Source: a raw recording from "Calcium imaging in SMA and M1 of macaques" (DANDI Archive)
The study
The authors image projection neurons in deep layers of the supplementary motor area (SMA) and primary motor cortex (M1) of four rhesus macaques, at rest or during arm reaching. They ask how activity differs between conditions, and whether cells are active in synchrony or in repeating sequences.

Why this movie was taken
It is one of many recordings, from the resting condition: awake female macaque F, 5 years old, SMA, no task or stimulus. AAV-delivered GCaMP6f, mainly in projection neurons, brightens as calcium rises with firing. A head-mounted one-photon miniscope views the tissue through an implanted gradient-index lens. Left: raw fluorescence, mostly out-of-focus glow. Right: same field, local dF/F above each pixel's 25th percentile in this clip, diffuse background removed, asinh scale from 0 (black) to +6.1% (white). A steadily bright cell can therefore be dark on the right; fine speckle is noise, and tissue movement can outline vessels or steady spots. The clip covers 0 to 29.8 s of the excerpt, 150 frames about 0.2 s apart (10 Hz, 2 averaged), pixels binned 4x4. It was placed around one event picked at random from the authors' table; when and where is not stated. Motion and bleaching are uncorrected; the spatial scale is not recorded; the view may be rotated or mirrored.

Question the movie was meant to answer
Which spots, if any, change brightness at rest, when and for how long, and do any change together?

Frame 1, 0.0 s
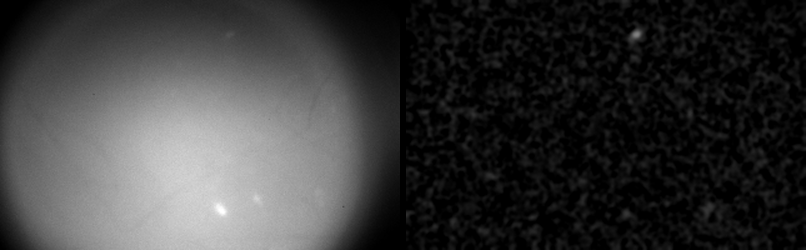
The system is a patch of deep-layer SMA in an awake, resting macaque. Its projection neurons send motor-planning output to M1, the striatum, brainstem and spinal cord, as known from other work (spinal projection: PMC7548435). When such a neuron fires, voltage-gated channels admit calcium, which binds GCaMP6f and raises its fluorescence within tens to hundreds of milliseconds. The signal then takes some hundreds of milliseconds or longer to fall as calcium is cleared, so bursts show up better than single spikes; in mouse cortex, most one- and two-spike events go undetected under typical imaging conditions (PMC8060029). With no task, the recording asks which neurons fire spontaneously, for how long, and whether any do so together.

At the start the patch is mostly quiet. One probable neuron near the lens edge already stands above its own baseline in dF/F although it is barely visible in the raw view, so its calcium is already raised, probably by very recent firing. The brightest raw spot, on the opposite side of the field, shows only a weak rise, and its smaller neighbour shows none. Their brightness therefore reflects mainly a high standing signal, from strong expression, sustained calcium or an unhealthy cell. A faint diffuse patch beyond them is too near noise to call. Thin dark lines are probably blood vessels, crossing glow from out-of-focus cells and processes.

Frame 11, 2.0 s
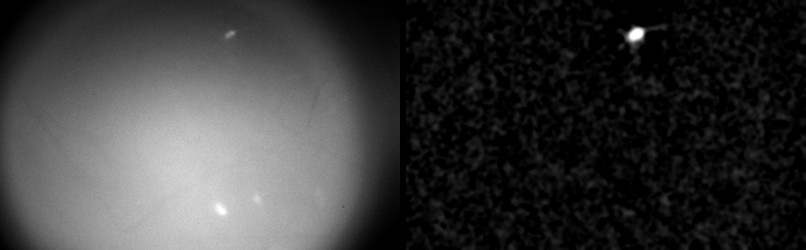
The neuron near the lens edge fires in at least two bouts, with calcium building up across them. Its GCaMP6f signal climbs steeply to 0.6 s, sags until 1.2 s without returning to its starting level, then climbs again through 1.6 s to its strongest at 2.0 s, when the cell also stands out clearly in the raw view. The second bout probably began before calcium from the first had been cleared, so the two add; spike numbers cannot be read from this.

At the high points, a thin process lights up beside the soma, with a shorter, fainter one toward the field centre. They are probably its dendrites, filled with calcium by back-propagating spikes or synaptic input, which supports calling this spot a neuron.

The smaller steady cell brightens weakly from 0.4 to 1.0 s, overlapping the first bout, and again from about 2.0 s. The brightest steady cell neither brightens clearly nor shifts, so tissue movement is an unlikely cause; modest firing in the smaller cell fits better. That makes it a living, responsive cell on a bright background, and its overlap with the lens-edge neuron a weak hint of co-activity that could be chance.

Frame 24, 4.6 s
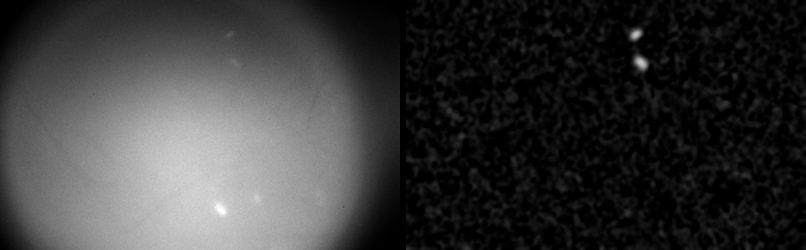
The first neuron is recovering while a close neighbour starts to fire. From 2.0 s the first cell's GCaMP6f signal falls steadily with no new rise, losing half its height in about 1.1 s, so its strong firing has probably stopped and pumps and exchangers are clearing calcium. It is still above baseline at 4.6 s, which is slow for GCaMP6f after a few spikes; a large calcium load, indicator buffering or continued sparse firing could each explain this. Its processes fade almost completely by 2.8 s, perhaps because thin dendrites clear calcium faster, or simply because their weak signal sinks into noise first.

Two weak spots beside the dark vessel flash meanwhile, a blurred one at 2.6–2.8 s and a small one at 3.0 s. They could be faint neurons or passing blood. The smaller steady cell stays weakly raised to about 2.8 s and then sinks, while the brightest shows no clear response.

Between 4.2 and 4.6 s a second compact spot appears just toward the field centre and becomes faintly visible in the raw view too. It is probably another soma, since it rises while the first cell falls. Its onset comes more than 2 s after the first cell's peak, so the two are not synchronous here; one such succession cannot establish a sequence or a connection.

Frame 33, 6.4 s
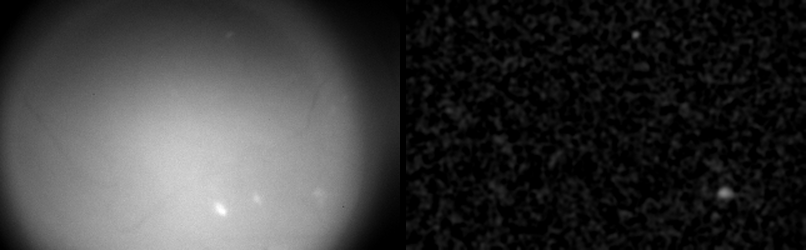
Activity passes briefly through single cells, with no two strong responses starting together. The second neuron's GCaMP6f signal stays high until 4.8 s, drops by 5.2 s and is nearly lost in noise by 5.8–6.0 s. Clearing within about a second suggests a short burst with a smaller calcium load than in the first cell, which is still fading slowly without a new rise.

From 5.4 to 5.6 s a third, blurrier spot rises farther toward the field centre and is almost gone by 6.0 s. It is probably a neuron outside the focal plane firing briefly, since light from such cells spreads. The smaller steady cell rises weakly at 5.6 s while the tissue holds still, probably with a few spikes of its own. By 6.4 s a fourth compact spot rises beyond the two steady cells and brightens in the raw view too, probably another active soma. It lies nearer the lens edge than the faint patch seen at the start, so the two are not the same source.

A faint streak at 5.8–6.2 s slides along a dark vessel and around its bend. It is probably a stretch of blood with few red cells, which absorbs less of the glow, rather than tissue movement or an active process. The staggered onsets do not establish a repeating sequence.

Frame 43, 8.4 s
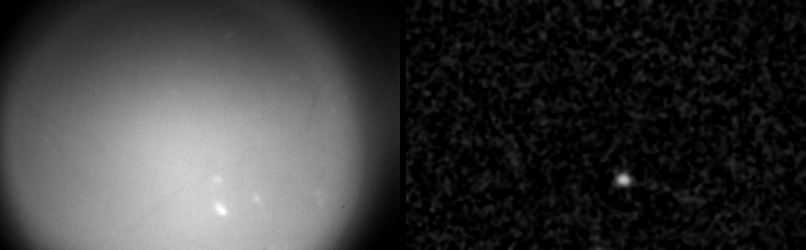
The patch falls nearly silent, then a fifth neuron fires. The fourth cell's GCaMP6f signal loses half its height within about 0.3 s of its 6.4 s peak, and a faint tail lingers to about 8.0 s. Its burst was probably short, with a modest calcium load cleared fast at first and then slowly. The first neuron sinks almost to noise by 7.4–8.0 s, more than 5 s after its peak. Because other cells drop much sooner, its slow recovery probably reflects its own larger load, stronger buffering or sparse continued firing, rather than a property of the indicator alone.

From 7.4 to 8.0 s no soma shows a new rise. Then, between 8.0 and 8.4 s, a compact soma rises beside the brightest steady cell and becomes obvious in the raw view too, as expected for a strong burst. A very faint streak beside it could be a process, but is too near noise to call. The adjacent steady cell does not respond, and this onset too stands alone, so synchrony still has no support.

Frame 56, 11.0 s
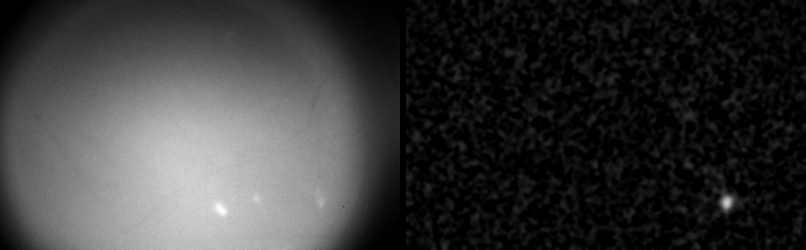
The fifth neuron's burst ends quickly, the patch goes quiet, and a sixth neuron fires right next to the fourth. The fifth cell's GCaMP6f signal is already weak by 8.8 s and near noise by 9.2 s, so its calcium load was probably cleared within about a second, as in the other brief responders.

The smaller steady cell rises weakly at 8.6 s and a small spot beside the dark vessel at 8.8 s; both fade over about a second. The brightest steady cell holds its place exactly, so tissue movement is an unlikely cause. The vessel spot lies where one flashed at 3.0 s, which favours a small neuron over passing blood. The two may be neurons firing within 0.2 s of each other, but both are weak and one coincidence could be chance.

No soma stands clearly above noise from 9.6 to 10.6 s. By 11.0 s a compact soma beyond the two steady spots is strongly bright in dF/F and brighter in the raw view. Its centre lies nearly a soma's width from the fourth neuron's, toward the lens edge, so it is a different cell. Two neighbours here have fired more than 4 s apart, each without the other; nothing else clearly joins.

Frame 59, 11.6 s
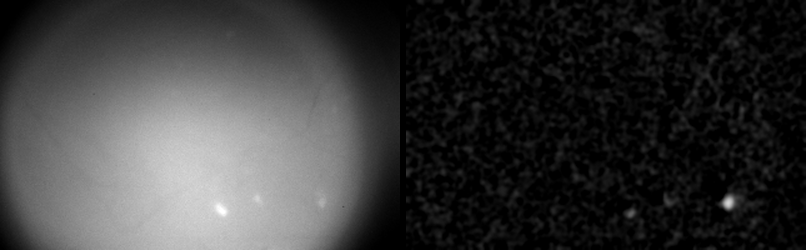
The sixth neuron carries its burst through a peak and begins to recover. Its GCaMP6f signal climbs further from 11.0 to 11.2 s, stays high at 11.4 s and is lower by 11.6 s, though still far above baseline. Calcium entry therefore probably continued until about 11.2 s, after which clearance started to win. The short plateau could mean a few more spikes, or just the indicator's slow release of calcium. A faint bump beside the soma at 11.2 s does not persist, so it cannot be called a dendrite. The fourth neuron, just beside it, shows no burst of its own.

At 11.6 s both steadily bright cells show weak rises, but these look mainly like tissue movement rather than firing: each rise sits toward the same side of its cell, the smaller one as a crescent, and the active soma shifts slightly the same way. The cells do move here, unlike at 8.6–8.8 s, when the smaller one rose while the tissue held still. No other soma convincingly joins the burst, so it still gives no evidence of synchrony.

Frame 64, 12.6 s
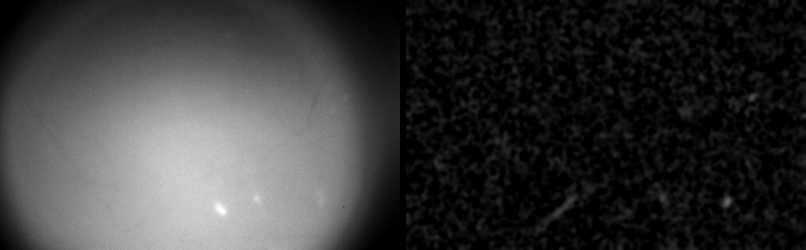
The sixth neuron keeps recovering while the tissue around it briefly shifts. Its GCaMP6f signal loses half its height in about 0.5 s and is still above baseline at 12.6 s, about 1.4 s after its peak. The remaining tail could be slow clearance of a larger load or a few late spikes.

At 11.8–12.0 s both steadily bright cells brighten along one side, the active soma looks smeared, and vessel lines appear together. The steady cells move by roughly a tenth of a soma's width and are back by 12.2 s. Such a joint, reversible change fits brain movement, not synchronous firing. The streaks at 12.4 and 12.6 s are different: the tissue is back in place, and the streak moves down the same vessel as the one near 6 s, so they are probably passing blood.

One small spot near the lens edge, beyond the dark vessel, appears with the movement but stays faintly bright to 12.6 s. It sits on a faint standing raw spot, so it may be a weakly active neuron, though its timing and changing shape leave displacement possible. The smaller steady cell also begins a weak rise by 12.6 s without moving.

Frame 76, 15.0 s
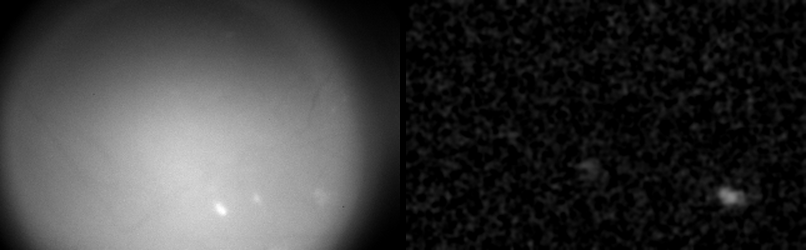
The sixth neuron finishes recovering, the patch goes quiet, and a broad source appears over the pair of neighbours. The sixth soma's GCaMP6f signal fades at 13.0 and 13.4 s and is lost in noise by about 13.8 s, over 2 s after its peak, so clearance largely completes between bursts.

A new rise starts by 14.4–14.6 s and is much stronger at 15.0 s, with a raw glow. It covers more than twice the area of either compact soma and is centred between them and slightly to one side, so neither cell's outline accounts for it. A third, out-of-focus neuron overlapping both is likeliest; weak joint firing of the pair could contribute. The steady cells stay dark and still, which argues against movement.

A faint, blurred patch also appears near the field centre at 15.0 s, perhaps an out-of-focus neuron. Its overlap with the stronger response is at most a hint of co-activity, as it has only just appeared.

The smaller steady cell stayed weakly raised to 13.4 s with the tissue still, so weak firing is now the better reading, while the streak that followed the vessel to 13.2 s was passing blood. The spot near the lens edge faded by 14.2 s after changing shape, so it remains undecided.

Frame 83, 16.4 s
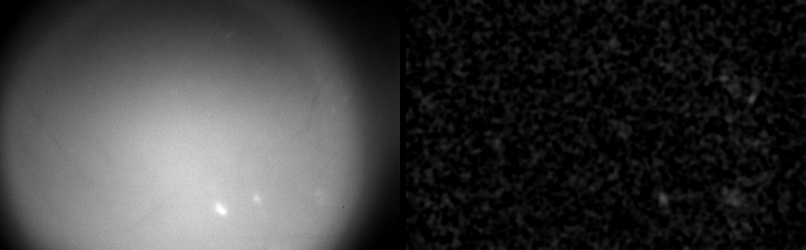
The broad source over the paired neurons ends its response and clears calcium, while the smaller steadily bright cell begins to respond. The broad GCaMP6f signal holds near its peak to 15.2 s, then falls steadily and is only a faint glow by 16.4 s. Strong firing has therefore probably stopped. Because the signal stays broad as it falls, with neither compact soma outlasting the rest, an out-of-focus third neuron still fits best, though joint weak activity of the pair remains possible.

The faint patch near the field centre weakens by 15.2 s and is lost by 15.4 s, well before the stronger site recovers. If it is a neuron, its response was brief, and a single overlap is too little to call coordinated firing.

The smaller steady cell rises weakly from about 16.0 s and strengthens to 16.4 s. The brightest cell stays dark and neither cell shifts, which favours firing over movement; this matches the cell's earlier weak rises.

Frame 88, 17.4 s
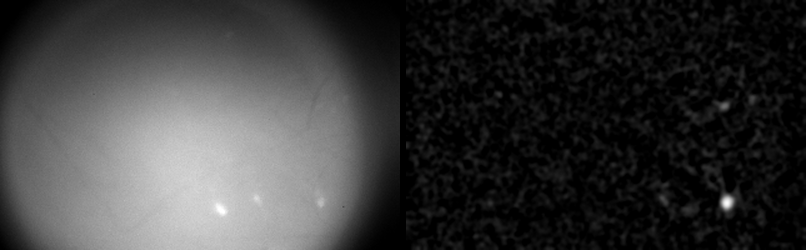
The sixth neuron fires again, as a compact response distinct from the broad one before it. The blurred glow is nearly lost by 16.8 s, with a trace at 17.0 s. The GCaMP6f signal then climbs steeply at 17.2 and 17.4 s in a sharp soma at the place that was active at 11.0 s, also clear in the raw view, as calcium entry outpaces clearance. This soma is smaller than the earlier glow and offset from its centre, so the 15.0 s response more likely came mainly from an overlapping, out-of-focus neighbour. Faint lines beside the soma are too weak to call dendrites.

A small spot beside the dark vessel also appears at 17.2 s and is still there at 17.4 s, in the same place as at 3.0 and 8.8 s. Its recurrence and the still tissue favour a small neuron. It starts within the same 0.2 s as the sixth neuron, a hint of synchrony, but this spot has also risen without that cell, so one coincidence could be chance.

The smaller steady cell is strongest near 16.8 s and eases by 17.4 s without returning to its lowest level, while the brightest cell remains dark. This still favours modest firing.

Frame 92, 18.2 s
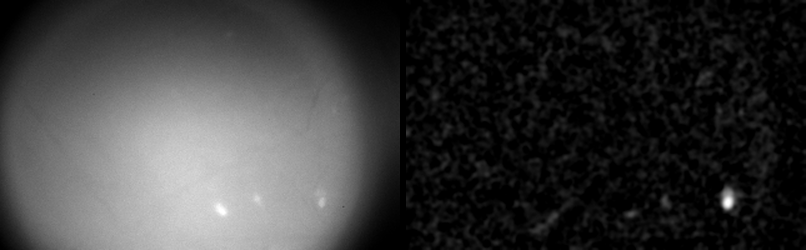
The sixth neuron passes the peak of its burst, and a second source, probably the fourth neuron, lights up beside it. The sixth cell's GCaMP6f signal peaks at 17.6–17.8 s; its raw glow has lost roughly a quarter of its rise by 18.2 s, though dF/F stays near the display ceiling. At 17.6 s faint branching lines extend from the soma toward the field centre, and shorter ones remain at 17.8 s. They are probably its dendrites carrying calcium, now better supported because they meet the soma, though still close to noise.

At 18.0 s a shoulder appears on one side of the soma, and by 18.2 s it is a distinct lobe, also visible in the raw view. It lies close to where the fourth neuron fired at 6.4 s, so that cell responding weakly about 0.8 s later is likelier than movement; calcium in a thick proximal dendrite remains possible.

The spot beside the dark vessel has mostly faded by 17.8 s, a brief response. At 18.2 s both steady cells shift slightly, so the weak rise on one edge of the brightest is probably movement. The streak at 18.0–18.2 s runs along the vessel that carried earlier streaks, so blood passing is likelier there.

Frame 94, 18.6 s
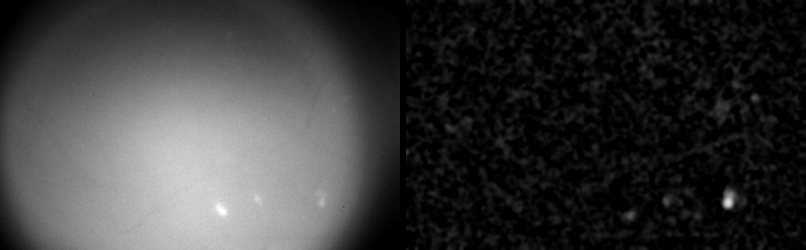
The sixth neuron has begun to recover, and its weaker neighbour fades faster. The sixth soma's GCaMP6f signal eases by 18.4 s and is clearly lower by 18.6 s, in the raw view too, so calcium clearance now outpaces entry. The second lobe drops sooner and farther, and at 18.6 s it is clearly the dimmer of the two. Its later start and quicker fall suggest a small calcium load, as expected if the fourth neuron fired only a few spikes, though a dendrite of the sixth cell or slight movement could also redistribute the light.

Both steady cells are displaced slightly throughout 18.2–18.6 s, and their weak rises change shape from frame to frame, so the tissue is moving and joint firing is not needed to explain them; weak activity in the smaller cell may continue underneath. A small spot near the lens edge, beyond the dark vessel, reappears at 18.6 s where it appeared during the shift near 12 s. Its return with a second movement favours displacement of a standing spot over firing.

Faint streaks lie along different vessels at 18.2 and 18.4 s; passing blood and slight movement could both contribute.

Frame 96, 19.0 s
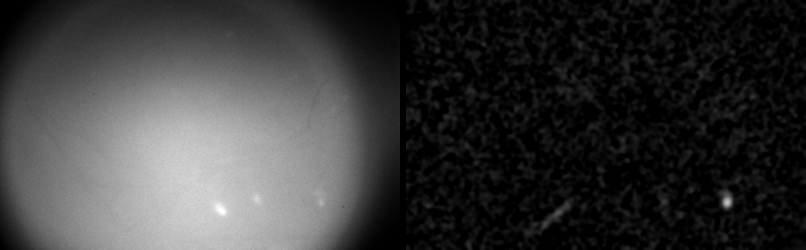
The sixth neuron recovers alone after its neighbour's weak response has ended. The lobe at the fourth neuron's place is almost gone by 18.8–19.0 s, while the sixth soma stays well raised and is only modestly dimmer at 19.0 s. Unequal recovery fits two overlapping cells with different calcium loads, though a soma and its thick dendrite, or a slight shift, remain possible.

A faint streak advances along one vessel path, from the active site's side at 18.6 s toward the opposite side of the field by 19.0 s. The tissue has settled by then and the steady cells' weak rises have eased, so a stretch of vessel with few red cells, which absorbs less light, explains it better than movement. It follows the same route, in the same direction, as the streaks near 6 and 12.6 s, so this vessel seems to carry such gaps repeatedly.

The spot near the lens edge weakens and vanishes by 19.0 s as the movement ends, leaving firing unproven. No other soma joins in.

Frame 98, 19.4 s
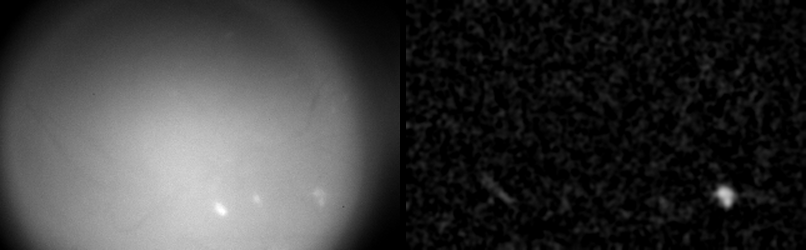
The fourth neuron fires strongly while the sixth is still recovering. The almost faded lobe's GCaMP6f signal climbs at 19.2 s and is broader and brighter than its partner by 19.4 s, with a matching glow in the raw view. Its centre is where the fourth neuron fired at 6.4 s. The sixth cell's lobe stays raised without a comparable surge. Since one lobe rises alone and the steady cells stay nearly unchanged, two independently active neurons explain the pair better than a soma with its dendrite or a tissue shift. The two signals overlap, but their onsets are about 2 s apart, so this is overlap in calcium, not synchrony of firing.

The faint streak rounds a bend at 19.2 s and continues along the next stretch by 19.4 s, while a faint dark line appears where it had been. This strengthens the blood-flow reading: a plasma gap, or possibly a white cell, is probably travelling through a small vessel, with red cells refilling behind.

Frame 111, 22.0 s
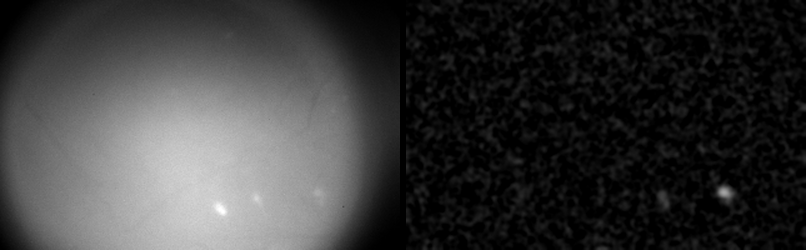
The fourth neuron carries its burst to a peak, then slowly clears calcium. Its GCaMP6f signal is strongest near 20.0–20.2 s, when a faint line, perhaps a dendrite, reaches from it toward the lens edge. The signal then falls steadily, by half in about 1.3 s, and is still well raised at 22.0 s, suggesting a large calcium load or a few late spikes. The sixth cell's lobe shrinks to a trace by about 21.2 s, so it probably did not fire strongly again.

At 19.6 s the small spot beside the dark vessel rises again at its usual place, stays bright at 19.8 s and fades over the next half second; with four brief responses at one point, a small neuron is likely. A blurred patch farther along that vessel follows, clearest at 20.8 s. It sits where a patch rose at 2.6 s, on a faint standing raw spot, so an out-of-focus neuron now fits better than passing blood.

The smaller steady cell, still weakly raised since 16 s, rises further at 21.6–22.0 s while the brightest stays dark and still, again favouring weak firing, well after the fourth neuron's peak.

The travelling streak continues toward the opposite edge by 20.0–20.2 s, supporting flow through a vessel.

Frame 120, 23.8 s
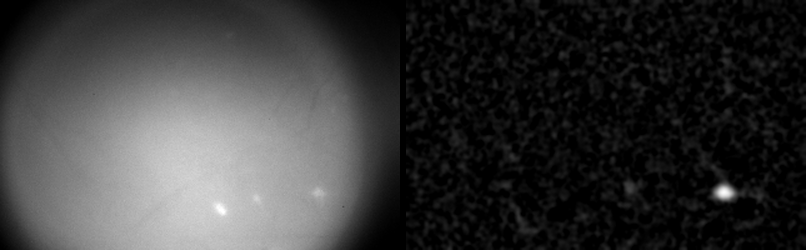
The fourth neuron fires a strong new burst before its earlier calcium load is fully cleared. Its GCaMP6f signal falls to roughly a quarter of its last rise by 23.2 s, then climbs from 23.4 s and steeply to 23.8 s, with a clear glow in the raw view. The response is compact and stays at that cell's centre, while the sixth neuron's place stays near baseline. At 23.8 s a faint line runs from the soma toward the field centre, probably one of its dendrites filling with calcium.

A blurred spot near the brightest steady cell, on its field-centre side, rises suddenly at 23.4 s, is strongest in that frame and fades steadily through 23.8 s. Its fast rise and slower fall fit an out-of-focus neuron firing briefly. It starts within 0.2 s of the fourth neuron's burst, the closest pairing with a strong response besides that at 17.2 s, but one coincidence can still be chance.

The smaller steady cell eases by 22.8 s and does not join. A vessel streak at 23.4–23.8 s moves along the same path, and in the same direction, as the earlier ones, leaving a dark line behind, which fits passing blood.

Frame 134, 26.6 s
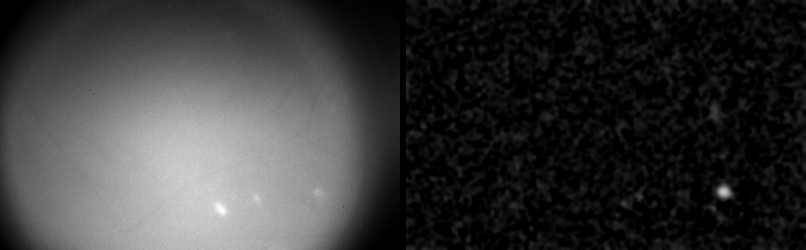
The fourth neuron carries its burst to a peak, then slowly clears a large calcium load. Its GCaMP6f signal strengthens to 24.0–24.2 s, stays near its highest to 24.6–24.8 s and falls steadily from 25.0 s, yet is still well above baseline at 26.6 s. The fall to half takes about 1.6 s, against about 0.3 s after its burst at 6.4 s, so more spikes, or a few late ones, probably added calcium.

At 24.2 s a thin process extends from the soma toward the nearby lens edge, as the line toward the field centre is lost. It runs the way this cell's line ran at 20.2 s, shortens by 24.8 s and is nearly gone by 25.2 s, so it is probably a dendrite dropping into noise before the soma does. No second lobe appears, so the sixth neuron probably stayed quiet.

The blurred spot near the brightest steady cell is gone by 24.4–24.8 s and rises again at 25.2 s without the fourth neuron, so the pairing at 23.4 s weakens. A sharper spot flashes at 25.4–25.6 s slightly closer to the smaller steady cell; it is a separate source, perhaps another neuron. A faint patch on the dark vessel at 26.2–26.6 s could be passing blood or an out-of-focus neuron.

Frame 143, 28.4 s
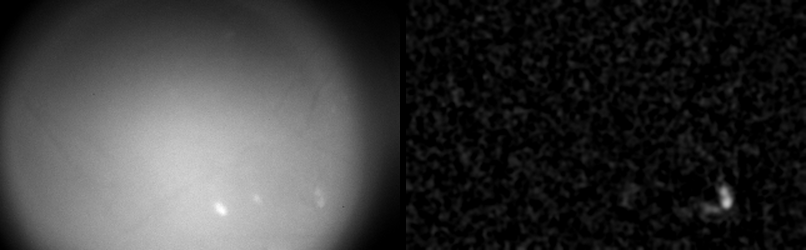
The sixth neuron fires while the fourth is still recovering. The fourth cell's GCaMP6f signal declines slowly through 28.0 s with no new rise, more than 3 s after its peak, extending its slow clearance. Between 28.2 and 28.4 s a second lobe appears on its lens-edge side and becomes the brighter of the two, clear in the raw view too. It sits exactly where the sixth neuron fired at 11.0 and 17.2 s, and the fourth holds its place, so this is the same cell in a third burst.

A faint patch beside it, toward the steady cells, is already visible at 28.2 s, before the sixth soma rises, and strengthens at 28.4 s. It lies near the faint patch of the first frame. Its earlier start makes a separate blurred neuron likelier than a dendrite of the sixth cell.

The patch on the dark vessel fades by 27.2 s. Another rises farther along at 27.6–28.0 s and is fading by 28.4 s; it returns to the place active at 2.6 and 20.8 s, which fits a recurring out-of-focus neuron better than passing blood. The blurred spot near the brightest steady cell returns only faintly at 28.4 s, too weak to count as co-activity.

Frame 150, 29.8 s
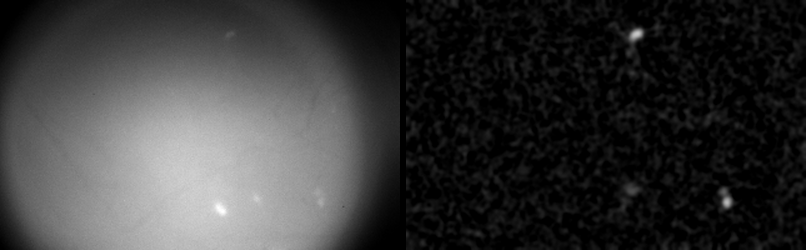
The first neuron fires again as the sixth neuron's burst subsides on the other side of the field. Near the lens edge, a compact soma appears by 29.6 s at the first neuron's place and strengthens by 29.8 s in the raw view too, with a faint line toward the field centre that may be a dendrite. It has been quiet for about 20 s since its first load cleared.

The sixth neuron's GCaMP6f signal peaks around 28.6–28.8 s, then falls by half in about 0.7 s as clearance overtakes calcium entry, though it is still raised at 29.8 s. It falls about as fast as after this cell's earlier bursts, and faster than in the fourth. The side patch brightens at 28.6 s and is nearly gone by 29.2 s, probably a blurred neighbour responding briefly. The fourth neuron's lobe stays dimmer without a clear new rise.

The blurred spot near the brightest steady cell returns at 29.8 s, just after the lens-edge rise. Its recurrence at one place favours an out-of-focus neuron, but it has paired with different cells, as chance would produce. Over this clip, then, resting activity is mostly staggered single-cell bursts; neither synchrony nor a repeating sequence is established.

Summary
Deep SMA neurons fire in this resting monkey as sparse bursts. Spikes admit calcium, GCaMP6f brightens, and the signal falls as calcium is cleared. A neuron near the lens edge peaks at 2.0 s and takes more than 5 s to recover. Brief responses follow in a close neighbour (4.4–5.8 s), a blurred spot (5.4–6.0 s) and a soma beside the brightest steady cell (8.2–9.2 s).

Two somata nearly a soma's width apart then dominate. The fourth neuron fires at 6.4, 19.2 and 23.4 s, probably weakly at 18.0 s; the sixth fires at 10.8, 17.2 and 28.4 s. A broad glow over both at 15.0 s is probably a third, out-of-focus cell. The lens-edge neuron fires again from 29.6 s. The smaller steadily bright cell shows repeated weak rises, probably firing; the brightest changes clearly only when the tissue moves, at 11.6–12.0 and 18.2–18.8 s.

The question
The movie answers this partly. It clearly shows spontaneous compact responses: the lens-edge neuron (0.0–2.0 s, again 29.6–29.8 s), brief responders lasting about 1–2 s, and two neighbours whose signals last from about 2 s to more than 4 s. Weaker recurrent spots include one beside the dark vessel (3.0, 8.8, 17.2, 19.6 s). These durations include calcium clearance, so they exceed the firing itself.

Synchrony is not established. No two strong responses start within 0.2 s of each other. Near-coincidences involving weak spots (8.6–8.8, 17.2, 23.4 and 29.6–29.8 s) are no more numerous than expected if each source kept its own timing but was shifted at random: 9 pairs, against about 11. No order of cells convincingly repeats, and 30 s is too short to exclude either pattern.

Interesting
1. Two neighbouring somata mostly fire separately, their calcium signals overlapping without shared onsets (17.2–19.4 s, 28.4–29.8 s). They may share input yet be driven independently. I am confident of two cells, less sure of the third, blurred one. Motion correction and source separation, then two-photon imaging, would test this.

2. Calcium recovery differs between cells and between bursts. The sixth neuron halves in about 0.5–0.7 s each time; the fourth takes about 0.3 s after its small burst but 1.3–1.6 s after its large ones; the lens-edge neuron takes about 1.1 s. Calcium load, sustained firing or indicator buffering could explain it. The difference is clear, its cause uncertain. Simultaneous electrical recording, or comparing decay with expression level, would separate these.

3. Faint streaks travel along one curved vessel, always in the same direction and at similar speed (near 6, 12.6, 19 and 23.6 s), with a dark line sometimes following. They are probably plasma gaps or white cells, and could mimic firing near vessels. I am fairly confident of flow, less of what passes. Faster imaging with a labelled plasma dye, in a calcium-independent channel, would test it.

